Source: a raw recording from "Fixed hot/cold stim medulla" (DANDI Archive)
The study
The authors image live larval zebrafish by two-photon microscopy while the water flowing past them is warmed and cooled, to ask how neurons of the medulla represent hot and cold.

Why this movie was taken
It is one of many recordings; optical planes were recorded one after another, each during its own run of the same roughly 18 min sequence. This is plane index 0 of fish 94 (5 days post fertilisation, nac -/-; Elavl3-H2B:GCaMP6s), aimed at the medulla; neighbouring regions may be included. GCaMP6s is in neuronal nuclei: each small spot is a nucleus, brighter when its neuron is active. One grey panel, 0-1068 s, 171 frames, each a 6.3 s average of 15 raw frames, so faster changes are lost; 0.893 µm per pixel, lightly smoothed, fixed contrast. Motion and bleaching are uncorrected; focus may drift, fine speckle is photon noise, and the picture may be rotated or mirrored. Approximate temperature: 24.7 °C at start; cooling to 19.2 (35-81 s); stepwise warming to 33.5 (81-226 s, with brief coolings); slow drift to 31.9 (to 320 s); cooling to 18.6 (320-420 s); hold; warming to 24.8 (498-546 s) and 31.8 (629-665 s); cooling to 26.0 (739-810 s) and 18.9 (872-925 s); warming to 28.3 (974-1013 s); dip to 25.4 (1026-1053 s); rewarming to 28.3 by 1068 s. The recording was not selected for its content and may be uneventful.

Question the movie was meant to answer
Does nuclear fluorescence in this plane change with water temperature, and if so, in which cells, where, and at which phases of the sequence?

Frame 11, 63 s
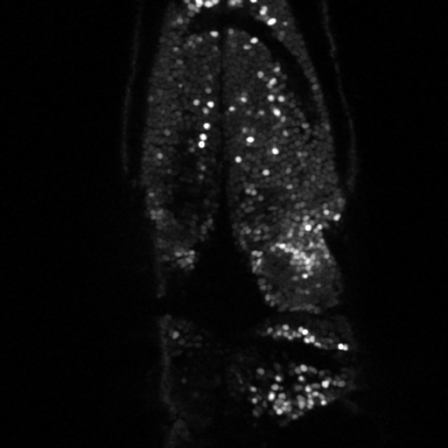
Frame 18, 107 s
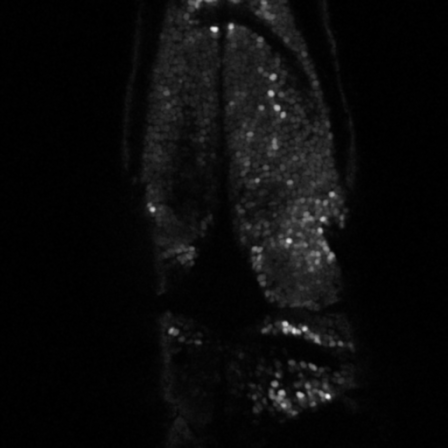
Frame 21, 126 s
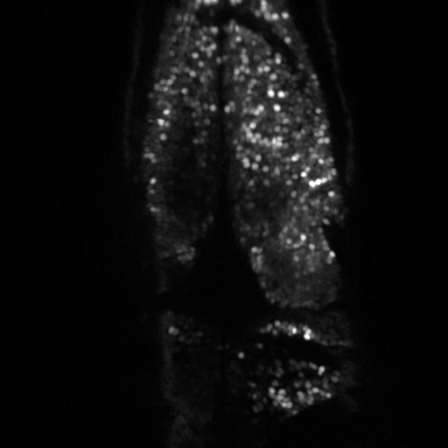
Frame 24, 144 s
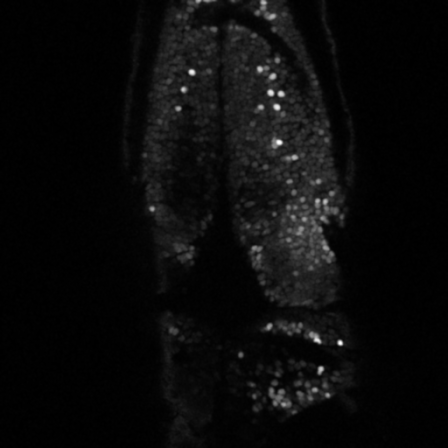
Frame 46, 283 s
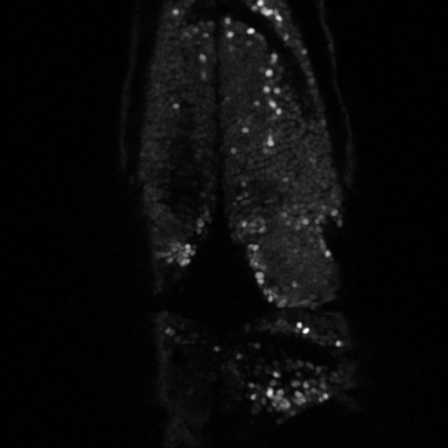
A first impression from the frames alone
Cold-responsive columns seem to read temperature relative to a slowly moving reference. Seen: columns begin near 24 °C in the first two coolings but near 28 °C from about 785 s, and some fire at 24.8 °C after cold although silent at 24.7 °C at the start. Coolings of about 1.5 °C (178-197 s) and 3 °C (1026-1053 s) do not recruit them. Neither a fixed threshold nor cooling rate alone predicts all of these. Inference: thermal comparison over tens of seconds to minutes, through adaptation in the skin receptors or in the hindbrain circuit, perhaps mixed with state.

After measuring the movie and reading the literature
Cold-driven hindbrain columns; changing threshold did not repeat
Neurons beside the midline of a larval zebrafish hindbrain light up in cold water and many fade while the cold lasts, but the warmer switch-on temperature seen late in one recording appeared in none of four others, so a slowly moving temperature reference is possible but not shown.

What is seen: columns of nuclei beside the midline of this larval medulla become active in the cold, in the main movie and in all four usable others. In the main movie the first reader's description largely holds. Of 47 paired cells, 96% switched on at a warmer temperature in the third cooling than in the second, by a median 4.1 °C; cells fired at 25 °C late after the cold but not at the start, and small dips did not recruit them.

What went against it comes first in weight. The warmer onset repeats in none of four other movies and is significantly reversed in two, including the second fish. The post-cold excess over the starting level is weak in one and reversed in three. A moving-reference model also predicts a cooler third onset, because the third cooling is slower and starts no warmer. The main movie's headline is thus unrepeated and does not follow from the proposed mechanism. Its cause is untested; run-specific state is my guess.

Is there any history dependence? Some, but less than my first analysis suggested. Choosing cells by the second cold inflated that epoch. With cells chosen at any cold nadir, a relative model with a 180 s average predicts unseen movies no better than temperature plus rate (mean R2 0.57 each). A free mixture of temperature and its 60 s average does slightly better (0.60) and beats temperature plus rate in four of five movies, failing in plane 7. Most cells fade during the 18.4 °C hold in four of five movies (52/68, 41/69, 45/67, 48/58; 28/56 in plane 7). A larger response after the hot hold is significant only in fish 92 (38/58 cells) and reversed in plane 7 (48 of 56 the other way).

Artefacts matter. Focus shifts with temperature and its history and could create or hide nuclei gradually. With focus terms relative temperature leads in three of five movies and trails in two. A lateral cluster fades as well, so fading could be partly optical. The 6.3 s averaging cannot create minute-long effects but hides fast adaptation and swims; single planes cannot follow cells that leave focus; display gamma was undone. Bleaching alone is unlikely: mean third-cold responses exceed or match the first in four of five movies.

There are two fish, one fixed sequence and no tail record, so nothing here generalises beyond these planes. Relative coding of cooling and slow cold adaptation are known in mammals. What remains is a modest, possible zebrafish case. Randomised coolings from several holding temperatures, with tail tracking and a structural channel, would decide it.

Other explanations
(1) Absolute temperature plus temperature-linked focus drift: about 20%. Within-movie CV, absolute+focus vs relative+focus: main 0.42/0.66, plane 1 0.83/0.90, plane 5 0.84/0.76, plane 7 0.44/0.56, fish 92 0.86/0.56; relative ahead in 3 of 5, behind in 2. Adding a burst proxy as well: -0.09/0.68, 0.74/0.87, 0.90/0.82, 0.59/0.59, 0.72/0.70. (2) Absolute temperature plus arousal, swimming or session time: about 15%, and a likely but untested cause of the unrepeated main-movie onset shift. Absolute+burst vs relative+burst: 0.68/0.83, 0.74/0.89, 0.60/0.84, 0.60/0.41, 0.67/0.76. The proxy contains cold-evoked activity and there is no tail record. For: cold 3 exceeds cold 1 in 49/68, 56/69 and 42/56 cells in three planes of fish 94; against, not in plane 5 (31/67) or fish 92 (26/58). (3) Temperature plus rate only: about 10%; it equals the pure relative model on unbiased cells, trails the free mixture in 4 of 5 movies, and wins in plane 7. (4) Probe calibration or thermal lag: a contributor that cannot be excluded; a pure lag as sole explanation fails (transfer R2 0.32, 0.20, 0.07 at 15, 30, 60 s). Tests needed but impossible here: randomised identical coolings from different holding temperatures, tail tracking, a structural reference channel, more fish.

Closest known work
Nearest: PMC9946826 (opened, passages): mouse cortex encodes cooling relative to the adapted skin temperature and warming as absolute temperature. Same: relative coding of cooling. Different: mouse, cortex, controlled adapting temperatures, seconds-long stimuli. PMC4591370 (opened, passages): model of mammalian cold endings with TRPM8 desensitisation giving adaptation and silence on rewarming; it cites Fujita et al. 2013 on ambient temperature shifting TRPM8 threshold (not opened). PMC12151342 (opened, passages): larval zebrafish swim initiation depends on absolute temperature and its change. PMC8456632 (opened; the searched words found only the reference list). Left as new: only the place, cold-driven midline columns in the larval medulla with some adaptation.

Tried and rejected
My first draft relied on cells chosen for cold 2 firing; there relative temperature led (mean 0.72 vs 0.62 absolute, 0.67 with rate). With other selections relative 180 s vs temperature plus rate is 0.61/0.63 (cold 3 cells), 0.60/0.61 (cold 1 cells), 0.57/0.57 (any); the lead was partly a selection effect. The draft's fish 92 matched-nadir argument is weakened: cold 1 was 1.7 °C warmer than cold 2; only cold 2 vs cold 3 is temperature-matched, and it holds in 24/47 (p=0.2) of cold-3-chosen and 38/58 (p=0.009) of any-cold cells. Draft statement that focus terms split the movies two and two was wrong: three to two. Rate alone near 0. Fish 90 discarded. First registration script failed; a check gave no output, rerun smaller as a check with up to 40 cells per movie.

